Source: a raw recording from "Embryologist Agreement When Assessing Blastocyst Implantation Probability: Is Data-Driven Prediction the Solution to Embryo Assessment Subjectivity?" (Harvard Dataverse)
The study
Each recording follows one human IVF embryo in a microwell. Embryologists and a model graded the videos for implantation probability, and three embryologists gave morphology scores. There are no treatment or control groups. This embryo's grades and outcome are not given.

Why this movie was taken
It is one recording from that collection, not chosen for any event, and may be uneventful. One living embryo lies in a round culture well (EmbryoScope-type incubator, inferred); the large bright ring is the well wall. Grey is label-free transmitted light at one focal plane, with no fluorescent marker, so parts out of focus may be unclear. 461 frames, about 15 min apart (slightly uneven), run from 1.7 h to 116.8 h on the instrument's clock; frame 100 = 26.5 h, 200 = 51.5 h, 300 = 76.5 h, 400 = 101.6 h. Clock zero is inferred to be insemination. Pixel size, insemination method and culture conditions are unknown; no stimulus is recorded. Every source frame in this span is kept. Corner labels are blanked, images shrunk to 360 px from compressed video, and nothing is registered; abrupt whole-field shifts in position, focus or brightness are probably from the instrument or dish handling.

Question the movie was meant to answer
How does this embryo's appearance change over the recording, and when, as a basis for judging its implantation potential?

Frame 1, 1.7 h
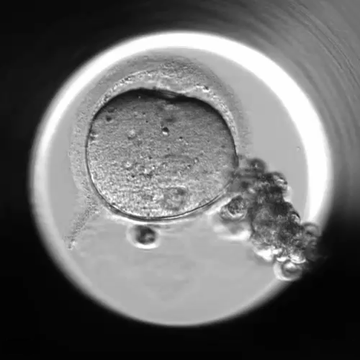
The system is a human egg at the very start of possible embryonic life: one large cell that should be enclosed by the zona pellucida, a glycoprotein coat that binds sperm, helps limit polyspermy and later holds the blastomeres together. Normally, a fertilising sperm triggers calcium oscillations, cortical granule release and completion of meiosis II with extrusion of a second polar body. Two pronuclei then form, and maternal stores drive the first cleavages until the embryonic genome takes over around the four- to eight-cell stage, before compaction and blastocyst formation. The recording tests whether and when this egg reaches those steps, the timing and shape on which embryologists judge implantation potential.

At 1.7 h the egg is still a single cell, with granular cytoplasm, a few small refractile inclusions and no clear pronuclei, as expected this early; fertilisation cannot yet be judged. I cannot identify a polar body with confidence. The coat is unusual: a hazy, granular layer arches over one side, separated from the flattened egg surface by a debris-filled space, but thins on the opposite side and trails off as a free-looking tail. The zona is probably distorted or torn, though adhering matrix or focus could mimic this. A clump of cumulus-corona cells still clings to the egg, so its removal was incomplete.

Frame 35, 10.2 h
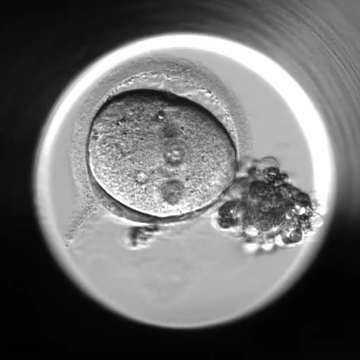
The egg stays a single cell but reorganises, and it may be forming pronuclei, though fertilisation is still unproven. Two rounded bodies lie in or over the central and lower cytoplasm by 3.2 h and persist. The central one is broad and pale until about 6 h, then darkens and narrows into a small ring with a bright core by 8.7–10.2 h. The lower one was already faintly present at 1.7 h, too early for a pronucleus, so it could be a vacuole or a cell lying over the egg. I see no convincing pair with nucleoli. Small vacuole-like inclusions become fewer in focus after 4.5 h.

The egg's surface under the thick coat stays flattened, although a shallow dent there smooths out, while the opposite side draws away from its thin lower envelope and opens a crescent of perivitelline space. Activation could cause this, but so could osmotic or mechanical relaxation.

The attached cumulus-corona cells pull into a compact mass, mostly between 7.5 and 8.7 h, probably by actomyosin contraction and loss of grip on the well. A clear bleb and the break-up of the lone neighbouring cell's outline suggest that some cells are dying.

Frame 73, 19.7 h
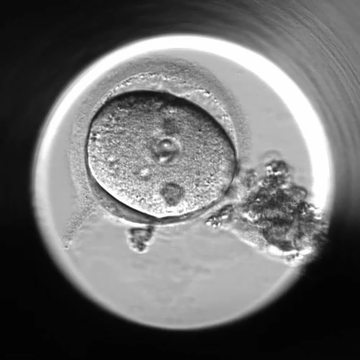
The egg remains one cell, and its central body comes to look like a nucleus, although normal fertilisation is not shown. Known two-pronuclear human eggs usually show both pronuclei with nucleoli by about 16–18 h, and another embryo in this collection shows two at that stage. Here only one rounded outline can be resolved. From 13.5 to 15.0 h it grows from a small ring into a larger, pale-rimmed body holding several bright spots. Its contents keep rearranging, and by 19.7 h it is a crisp round outline with bright cores. This suggests a pronucleus with nucleolus-like bodies, or two lying one above the other. A cluster of vacuoles remains possible. The lower body barely changes, favouring a stable inclusion or overlying cell. The perivitelline crescent persists without marked change.

The cumulus-corona cells are the active part. Their mass tightens at 11.7 h with loose rounded cells beside it, then from 13.5 h spreads behind a smooth, thin margin and reaches the well wall by about 15 h. That probably reflects renewed adhesion and actin-driven spreading, so although some cells may be dying, the mass as a whole is not. A small cluster stays near the egg, apparently held by a strand.

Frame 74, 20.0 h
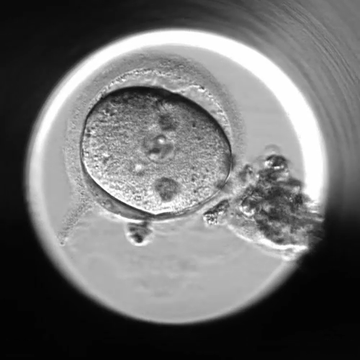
The egg does not visibly advance in this quarter-hour: it stays one cell with no cleavage furrow, and its outline and perivitelline crescent are unchanged.

The only change inside is in the central body, whose bright-cored ring now looks like a wider, fainter round outline holding two bright spots and a dark patch. A dark smudge between it and the thick-coated side is also clearer, while the lower body is stable. The whole well jumped sideways between these frames, so a small change of focal plane could explain all of this. A round outline enclosing bright spots still fits a pronucleus with nucleoli better than a loose group of vesicles, but there is no convincing pair and normal fertilisation remains unproven.

The cumulus-corona mass keeps its contact with the well wall, with only slight reshaping, consistent with continued adhesion rather than a new burst of spreading.

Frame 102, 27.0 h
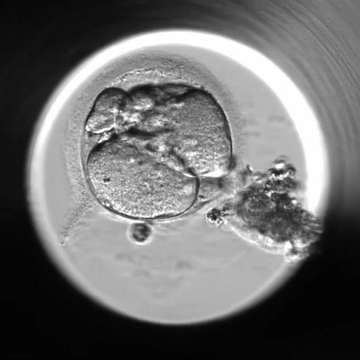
The egg completes a clean first division into two cells, then one daughter crumbles. The central round outline with its bright spots stays sharp to about 20.7 h and is gone by 21.2 h, leaving a vague patch, while the lower body persists. The cortex indents on opposite sides at 23.5 h, a single furrow is deep at 23.7 h, and by 24.0 h two smooth blastomeres lie side by side. That fits nuclear envelope breakdown, a bipolar spindle and actomyosin cytokinesis, so the central body was probably one or more pronuclei and the lower one was not. Normal fertilisation is still unproven, since activated eggs can also cleave.

Trouble starts after the furrow has closed. From 24.2 h the cells roll against each other and the daughter farther from the cumulus mass throws out folds and lobes along the new contact. By 24.7–25.4 h it has rounded up smaller, with a cluster of fragments beside it beneath the thick-coated side, still there at 27.0 h. Such rolling with fragmentation after the first division is known as twist-and-crumble movement, and fewer of these embryos reach the expanded blastocyst [PMC6521525]. An unstable cortex explains it better than a multipolar spindle. The lower body is no longer recognisable after division.

The cumulus-corona mass stays attached to the wall.

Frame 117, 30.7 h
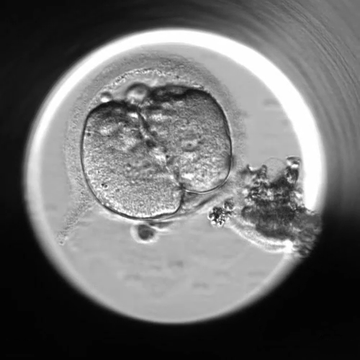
The embryo tidies up after its fragmenting first division, settling into two large blastomeres as most of the small lobes beneath the thick-coated side disappear as separate bodies. The cluster subdivides into rounded lobes up to 28.7 h. By 29.5 h the neighbouring blastomere's outline runs on into its former space, and by 30.7 h that cell fills it, with the cleft between the blastomeres steeper and only a few small spheres left outside. This is the daughter from which the lobes arose, so it fits lobes still joined by cytoplasmic bridges flowing back as cortical tension relaxes, or membrane fusion; fragment resorption is known in other human embryos. Some may instead lie above or below the cell, since refractile patches persist there.

The cluster therefore looks more like fragments or transient lobes than extra blastomeres, as expected after a division that made only two cells.

A faint rounded, spotted area appears in this blastomere by 28.7 h, and a small ring in its sister by 30.7 h. These may be re-forming interphase nuclei with nucleolar precursors, but vacuoles or granules remain possible.

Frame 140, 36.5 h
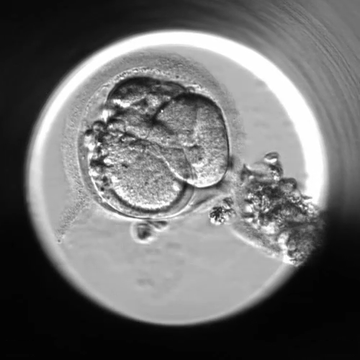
The embryo goes through its second round of cleavage, with its two blastomeres dividing out of step and shedding fragments. Both stay intact to 33.2 h; a cluster of tiny rings clear in the larger one at 31.7 h is gone by 32.7 h, possibly nucleolar precursors lost at nuclear envelope breakdown. By 33.5 h the blastomere nearer the cumulus mass has split into overlapping rounded profiles, with clear fragments alongside by 33.7 h, while its sister is still whole. The sister pulls away from its envelope at 34.0 h, fragments bead along its retracting edge by 34.5 h, and clefts cross the embryo by 35.5 h.

About nine and a half hours separate the first and second cleavages, somewhat short of the 11 h median in other blastocyst-forming embryos [PMC12477988] but well above the 5 h limit used to define abnormally rapid division [PMC10772106], and long enough for DNA replication. Fragments again suggest an unstable actomyosin cortex around cytokinesis.

By 36.5 h probably three or four overlapping blastomeres have settled. The first-dividing side is smooth again, its fragments resorbed or hidden; those opposite remain. A rounded spot in one cell may be a re-formed nucleus.

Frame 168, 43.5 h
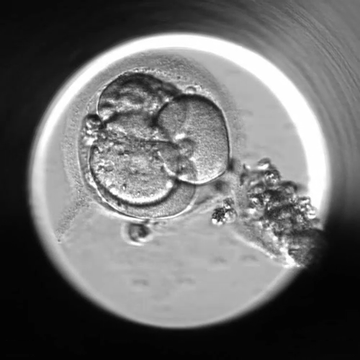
The embryo pauses between divisions and settles at what now looks like four cells, with no new furrow through 43.5 h. Four overlapping profiles fit: one under the thick coat, one facing the cumulus mass, a large granular one, and one partly hidden beneath it. This pause is probably interphase, when blastomeres replicate DNA and, in other human embryos, approach major genome activation; no nucleus is convincing here.

Meanwhile the cortex calms and fragments are cleared from the late-dividing side. The granular cell rounds up by 38.7 h, its beaded edge reduced to two clusters. The cluster lower on its flank flattens into the cell's border by 40.0 h, and a smooth membrane runs there by 41.2 h, with refractile granules just inside. That suggests reabsorption through remaining bridges or fusion, though fragments could lie over the cell. The other cluster persists in the cleft beside the thick-coated blastomere, which bulges into a smoother outline, so those fragments are probably fully detached.

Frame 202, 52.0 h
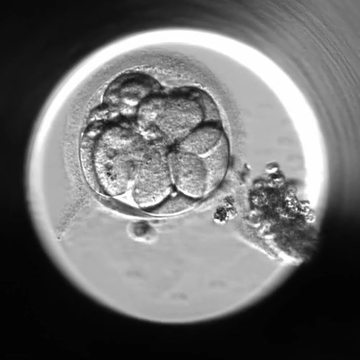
The embryo goes through its third round of cleavage, from four cells to roughly seven or eight, though overlap prevents an exact count. The blastomere facing the cumulus mass goes first, splitting into lobes by 45.0 h while the large granular cell is still whole. By 46.2 h the cell beneath the thick coat has shrunk to a smaller rounded profile, probably through division, and borders elsewhere shift. New clefts separate the granular region abruptly at 47.2–47.7 h and the cells resettle over the next hour; from 49.2 h the arrangement barely changes through 52.0 h, suggesting interphase.

The division wave starts about 11 h after the previous one, time enough for DNA replication. Cytoplasm is partitioned without overall growth, so cells become smaller. They now meet around a central junction, but their borders stay distinct, so this is packing rather than compaction.

Fragments persist in the cleft, supporting detachment. Small rings in the granular cell farthest from the cumulus mass, clearest at 48.7–50.5 h, are probably vacuoles, though nuclear structures remain possible.

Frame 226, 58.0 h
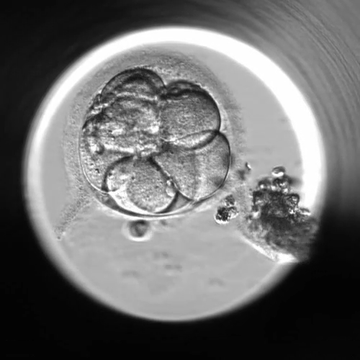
The embryo rests for most of this interval, then rearranges abruptly, probably as the first cells enter the fourth cleavage round. Its blastomeres hold their positions around the central junction through 56.0 h, as expected of interphase. By 57.0 h the notch in the large granular region has largely filled and its outline is rounder, while the blastomere under the thick coat broadens toward the envelope. By 58.0 h a deep new boundary separates a small rounded cell from a refractile, granular area above it. Mitotic rounding followed by cytokinesis fits, about 11–12 h after the last round, but cells sliding over one another could contribute.

The notch's filling suggests that its two lobes may have belonged to one cell, so my count of seven or eight may have been high.

The fragment-filled cleft is now less distinct, probably covered by shifted cells; resorption is unproven. Most other borders stay sharp, so compaction is not established, and the blurred granular area may simply be overlap.

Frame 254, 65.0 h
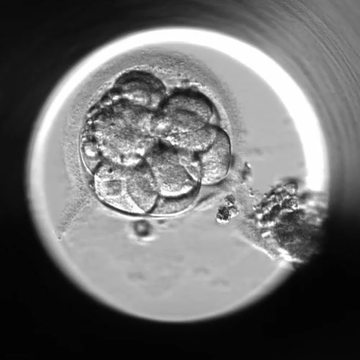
The embryo continues its fourth round of cleavage, with its blastomeres dividing one after another. A burst comes between 58.0 and 59.2 h: the small rounded cell gives way to two profiles, while the region facing the cumulus mass resolves into overlapping cells with a new granular body between them. This supports mitosis over mere sliding at 58.0 h. The large cell under the thick coat stays whole through 63.8 h, then shows two overlapping profiles by 65.0 h, a lag of about six hours. Roughly nine to eleven cells now seem likely, though overlap prevents a count.

Fragments stand out as small spheres along the side opposite the cumulus mass from 60.3 h and persist, so shedding or exposure of older fragments outpaces any resorption there. Borders remain sharp, so E-cadherin-driven compaction, expected soon in human embryos, has not visibly begun. A small squarish patch in one lower cell from 63.8 h could be a nucleus or merely overlap.

The cumulus-corona mass draws toward the wall and looks more beaded by 65.0 h, probably contraction or blebbing.

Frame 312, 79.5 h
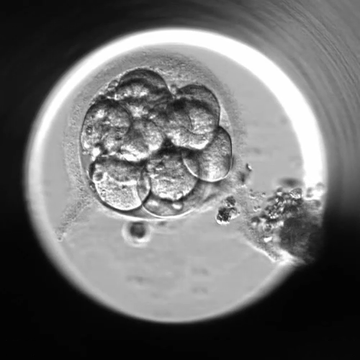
The embryo finishes a staggered round of cleavage, then slows without compacting. The large granular region is the most active: at 66.7–67.5 h a boundary crosses it and a small rounded profile appears beneath it, and by 69.8 h several cells stand there. Over the same half-hour the overlapping pair under the thick coat, toward the cumulus mass, gives way to smaller profiles around the central junction. These are probably late fourth-round or early fifth-round divisions, although sliding and overlap contribute. From 72.3 h most cells keep their places, and only the granular region shifts further, showing two rounder profiles by 79.5 h. I estimate ten to thirteen cells.

Borders stay sharp, outer faces bulge and a dark gap persists at the central junction, so cortical tension still outweighs cell-cell adhesion. In other human embryos compaction starts on average at about 79–89 h [PMC9883889, PMC12477988], so sharp borders at 79.5 h are not yet a delay, and nothing here indicates arrest.

Two bright spheres persist beside a lower cell from about 71 h, probably fragments or vacuoles, and its neighbour keeps a small ring, probably a vacuole. The squarish patch has gone by 67.5 h, leaving its identity open.

The cumulus-corona mass sheds refractile, bleb-like bodies, suggesting further cell death.

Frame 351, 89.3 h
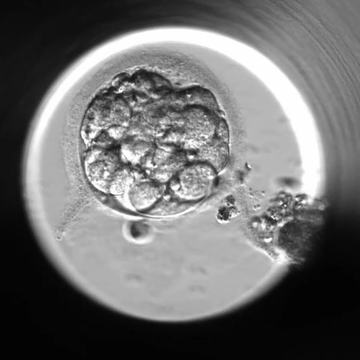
The embryo leaves its pause with another round of cleavage and begins to compact, though only partly. Cells mostly keep their places through 82.8 h. At 83.0 h the cell nearest the cumulus mass splits into two profiles, and from 83.3 h the smooth lower cell farthest from that mass folds, giving way by 84.3 h to narrower profiles around a dark cleft, probably by division. So several cells divide within about an hour, on opposite sides of the embryo, and the earlier quiet stretch was a pause rather than arrest.

On the side facing the cumulus mass, bulging cells flatten together from 84.3 h; by 86.0–87.8 h their borders blur into a smoother, granular block and the central gap is harder to trace. In other embryos, E-cadherin adhesion and actomyosin tension at the outer cortex draw cells together this way, although overlap also hides borders. This start lies within the average of about 79–89 h reported for other human embryos [PMC9883889, PMC12477988], if the clock began at insemination.

By 89.3 h at least two rounded cells stand out at the lower edge beside small spheres. They may be rounding for mitosis, newly divided, or failing to join. Fragments persist beneath the thick coat, apparently excluded. Probably more than fifteen cells are present, but no blastocoel is visible.

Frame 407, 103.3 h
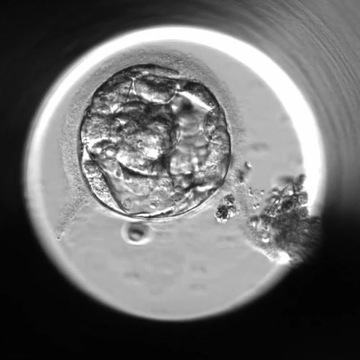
The embryo compacts almost fully, then becomes a blastocyst. At 91.5 h several cells still bulge, but by 94.0 h the rounded lower cells have joined a smooth mass whose borders nearly vanish and which pulls in from the envelope. This resolves my earlier doubt: those cells had not failed to join. A clear, lobed group beneath the thick coat stays outside, probably excluded cells or large fragments.

The morula loosens once before it cavitates. At 96.0 h a cell balloons out beneath the coat, and by 97.0 h separate borders show on the side facing the cumulus mass; the mass is smooth again by 98.0–98.5 h. Such decompaction and recompaction occurs in about 60% of human morulae, often without division [PMC9883889].

From about 100 h boundaries reappear, by 101.0 h a clear pocket opens on the side facing the cumulus mass, and by 103.3 h clear spaces extend down that side and below, while the embryo fills its envelope. In other mammalian embryos, outer cells seal with tight junctions and pump sodium inward, so water follows. The thin, stretched outer cells are probably trophectoderm, and the granular clump projecting into the cavity may be inner cell mass, though overlying cells could mimic it. The excluded group is now flattened against the coat, probably by this expansion.

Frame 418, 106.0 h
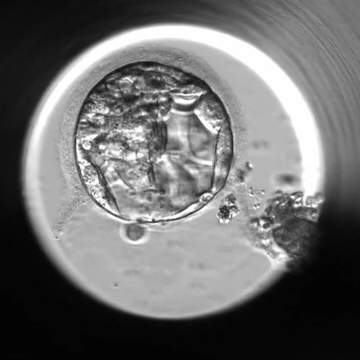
The blastocyst keeps pumping fluid and expands, stretching its outer wall. Its outline becomes rounder and about 4–5% wider, roughly 14% more volume if near-spherical, and presses evenly against the coat. Since cleavage adds little mass, the gain is probably water following ions into the sealed cavity.

On the side facing the cumulus mass, the cavity clears progressively. A rounded cell bulges into it at 103.8–104.8 h, then flattens into the wall by 106.0 h, while its neighbour becomes a long, straight-edged strip from 104.3 h. This supports trophectoderm under tension, though I see no division. A rounded profile low in the cavity at 104.3–105.0 h fades, probably flattening or leaving focus. Faint lines across the cavity may be borders of stretched overlying cells.

The granular clump loses its distinct lower edge and spreads into a broad, loose half, so my inner cell mass reading is less secure. The excluded group is now hard to separate from the wall; incorporation is unproven.

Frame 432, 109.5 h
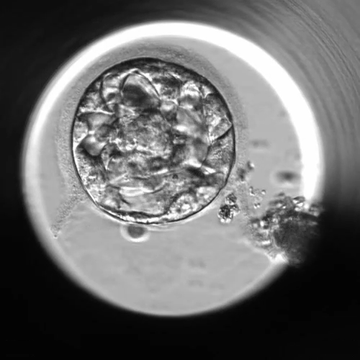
The blastocyst keeps expanding while its inner clump tightens, then its interior changes abruptly. From 106.5 to 108.3 h the granular clump draws into a rounded, sharp-edged mass against one wall, with a clearer cavity beneath it. Adhesion and cortical tension probably gather the cells, which restores some weight to my inner cell mass reading. A rounded wall cell bulges inward at 107.3–108.3 h and flattens by 109.0 h, when smooth, bleb-like lobes protrude from the clump.

By 109.5 h the broad clear cavity is gone from view. The granular mass now looks central, ringed by angular cells and small clear pockets. A collapse, with fluid leaking through loosened junctions, would usually pull the trophectoderm off the coat, yet the embryo still fills it and is about 3% wider than at 106.0 h. I therefore favour the blastocyst turning inside its coat, bringing the clump over the cavity, or a focus change; partial cavity loss with infolding remains possible.

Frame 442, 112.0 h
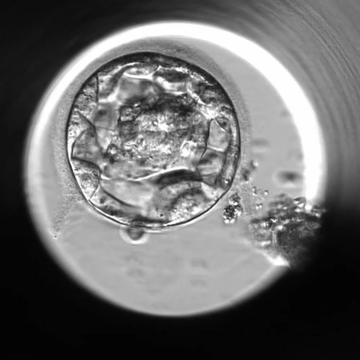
The blastocyst resumes strong expansion, so its pump and seals must still be working: it widens by roughly 6% from 109.5 to 112.0 h, about 20% more volume if near-spherical. It presses into the thick-coated side, where the hazy layer narrows, but no breach or hatching is visible. This makes the sudden loss of the clear cavity at 109.5 h look even less like a collapse, and more like a turn or focus change, though brief infolding remains possible.

By 110.0 h a clear, angular space surrounds the central granular mass. That mass draws into a darker-edged dome by 110.8–111.5 h, then looks broader at 112.0 h. It is probably inner cell mass seen face-on over the cavity, its cells reshaping by adhesion and cortical tension, although overlying trophectoderm could add to it.

Around it, wall cells meet at taut, straight borders that shift from frame to frame, as expected of trophectoderm stretched by fluid pressure. A granular cell at the lower wall bulges inward by 112.0 h; mitotic rounding is possible, but no division is seen.

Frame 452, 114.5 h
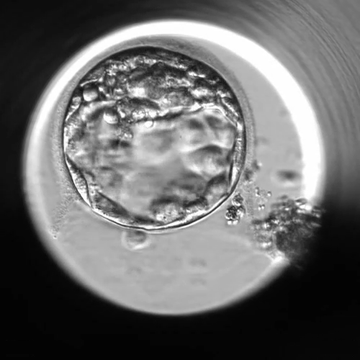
The inner clump lets go of a stretched position and gathers against the wall beneath the thick coat, while the blastocyst keeps expanding. Through 112.8 h a thin, taut edge anchors the clump toward the lower wall. By 113.3 h that edge is gone and the clump has rounded into a tight ball, as if a tether had released and cortical tension drew the cells in. By 114.5 h it is a broad band capping an open cavity.

Wedge-shaped wall cells on the far side hardly move, which argues against the whole blastocyst turning this time; a local tilt or focus shift may contribute. A clump anchored to one wall strengthens the inner cell mass reading.

Clear lobes and small rounded bodies protrude from it at 113.8 h; one stands apart at 114.0 h and is not recognisable by 114.5 h. These are probably blebs or shed, perhaps dying, cells.

The embryo widens about 4–5%, so pumping continues, with no hatching. The bulging lower-wall cell flattens by 112.5 h with no division seen.

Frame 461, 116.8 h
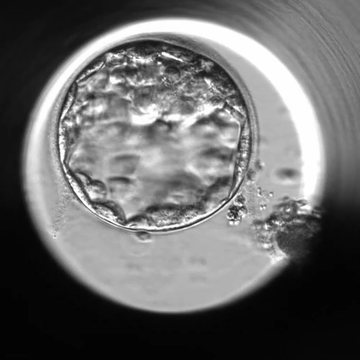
The embryo ends the recording as an expanded blastocyst, still inflating while its inner clump repeatedly stretches and gathers. It widens by another 4–6%, and the hazy layer outside it narrows further, so the trophectoderm's seals and ion-driven fluid transport still hold. The small body outside the lower envelope shrinks rather than grows, which argues against early hatching there.

The clump trails a tip with tiny bodies at 114.8 h, spans to the neighbouring wall by 115.3 h, then draws into a smooth-edged lens by 116.0 h. This repeats the earlier recoil and probably reflects cell adhesion working against cortical tension. It stays beneath the thick coat, supporting inner cell mass, but its edge is blurred again at 116.8 h.

Clear spheres sit beside it through 116.0 h; a large ringed body appears at 116.3 h and is gone by 116.8 h. Blebs, vacuoles or excluded cells leaving focus are possible.

Reaching this stage shows developmental competence despite messy early cleavage, but neither normal fertilisation nor implantation is proven.

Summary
A human embryo first divides a fixed volume of egg cytoplasm into smaller cells, then binds them together and sorts them into an outer pumping epithelium and an inner cell group. This egg showed one round, spotted, pronucleus-like body that was gone by 21.2 h, but no convincing pair. It cleaved cleanly into two cells at 23.5–24.0 h; only then did the cells roll and one crumble into fragments, most of which had merged or vanished from view by 30.7 h. It divided asynchronously at 33.5–35.5 h and 45.0–47.7 h. A drawn-out fourth round began around 57–58 h and further divisions ran to about 69 h. The embryo then paused at roughly ten to thirteen cells until 83 h. It divided again, compacted from 84 h into a smooth morula by 94.0 h, loosened briefly at 96–97 h, and opened a cavity by 101.0 h. From 106.0 to 116.8 h the blastocyst widened by roughly a fifth, probably because water followed ions pumped inward by trophectoderm with tight seals. A clump, probably inner cell mass, gathered beneath the thick coat. No hatching was visible. Attached cumulus-corona cells contracted, spread and shed blebs.

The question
The movie answers the descriptive part clearly for the main stages: two cells (24.0–33.2 h), about four (36.5–43.5 h), roughly eight (49.2–57.0 h), compaction (84.3–94.0 h), cavity opening (101.0–103.3 h) and expansion (106.0–116.8 h). Overlap makes counts beyond four uncertain. For judging implantation, the answer is only partial. Fragmentation after the first two divisions and a group left out of the morula count against the embryo. Cleavages at plausible intervals and an expanded, intact blastocyst count for it. Compaction was not clearly late: other human embryos start on average at about 79–89 h [PMC9883889, PMC12477988], and in one study morulae compacted within 94.9 h that formed blastocysts within 113.9 h gave more pregnancies [PMC6955590]; this embryo was near the first limit, and its clock zero is inferred. Normal fertilisation was not demonstrated, inner cell mass quality is blurred at 116.8 h, and neither ploidy nor outcome is given, so implantation cannot be predicted.

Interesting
1. The first division was clean, but fragments appeared within a quarter-hour of the furrow closing (24.0–24.7 h) and then disappeared (27.0–30.7 h), as did many from the second round (36.5–41.2 h). Rolling with fragmentation is called twist-and-crumble; in other work it lowered the chance of an expanded blastocyst but not live birth after transfer [PMC6521525]. Blastomeres may reabsorb fragments through remaining bridges, returning cytoplasm. I am confident of the order and less sure of reabsorption. Membrane-labelled, multi-plane imaging of donated embryos would test it.

2. A clear, lobed group stayed outside the compacting mass (94.0–98.5 h), then flattened against the coat during expansion. It may be fragments, or excluded cells, which could carry abnormal chromosomes. Exclusion is fairly clear; its identity is not. Nuclear staining, or sequencing the group separately from the embryo, would distinguish these.

3. The inner clump repeatedly stretched and recoiled (112.8–116.0 h) without obvious loss of expansion. Cell adhesion may be competing with cortical tension as the cavity grows. I am moderately sure of the motion and unsure of its cause; focus or tilt could contribute. Optical sections every few minutes, with lineage markers and mild myosin inhibition in research embryos, would test it.

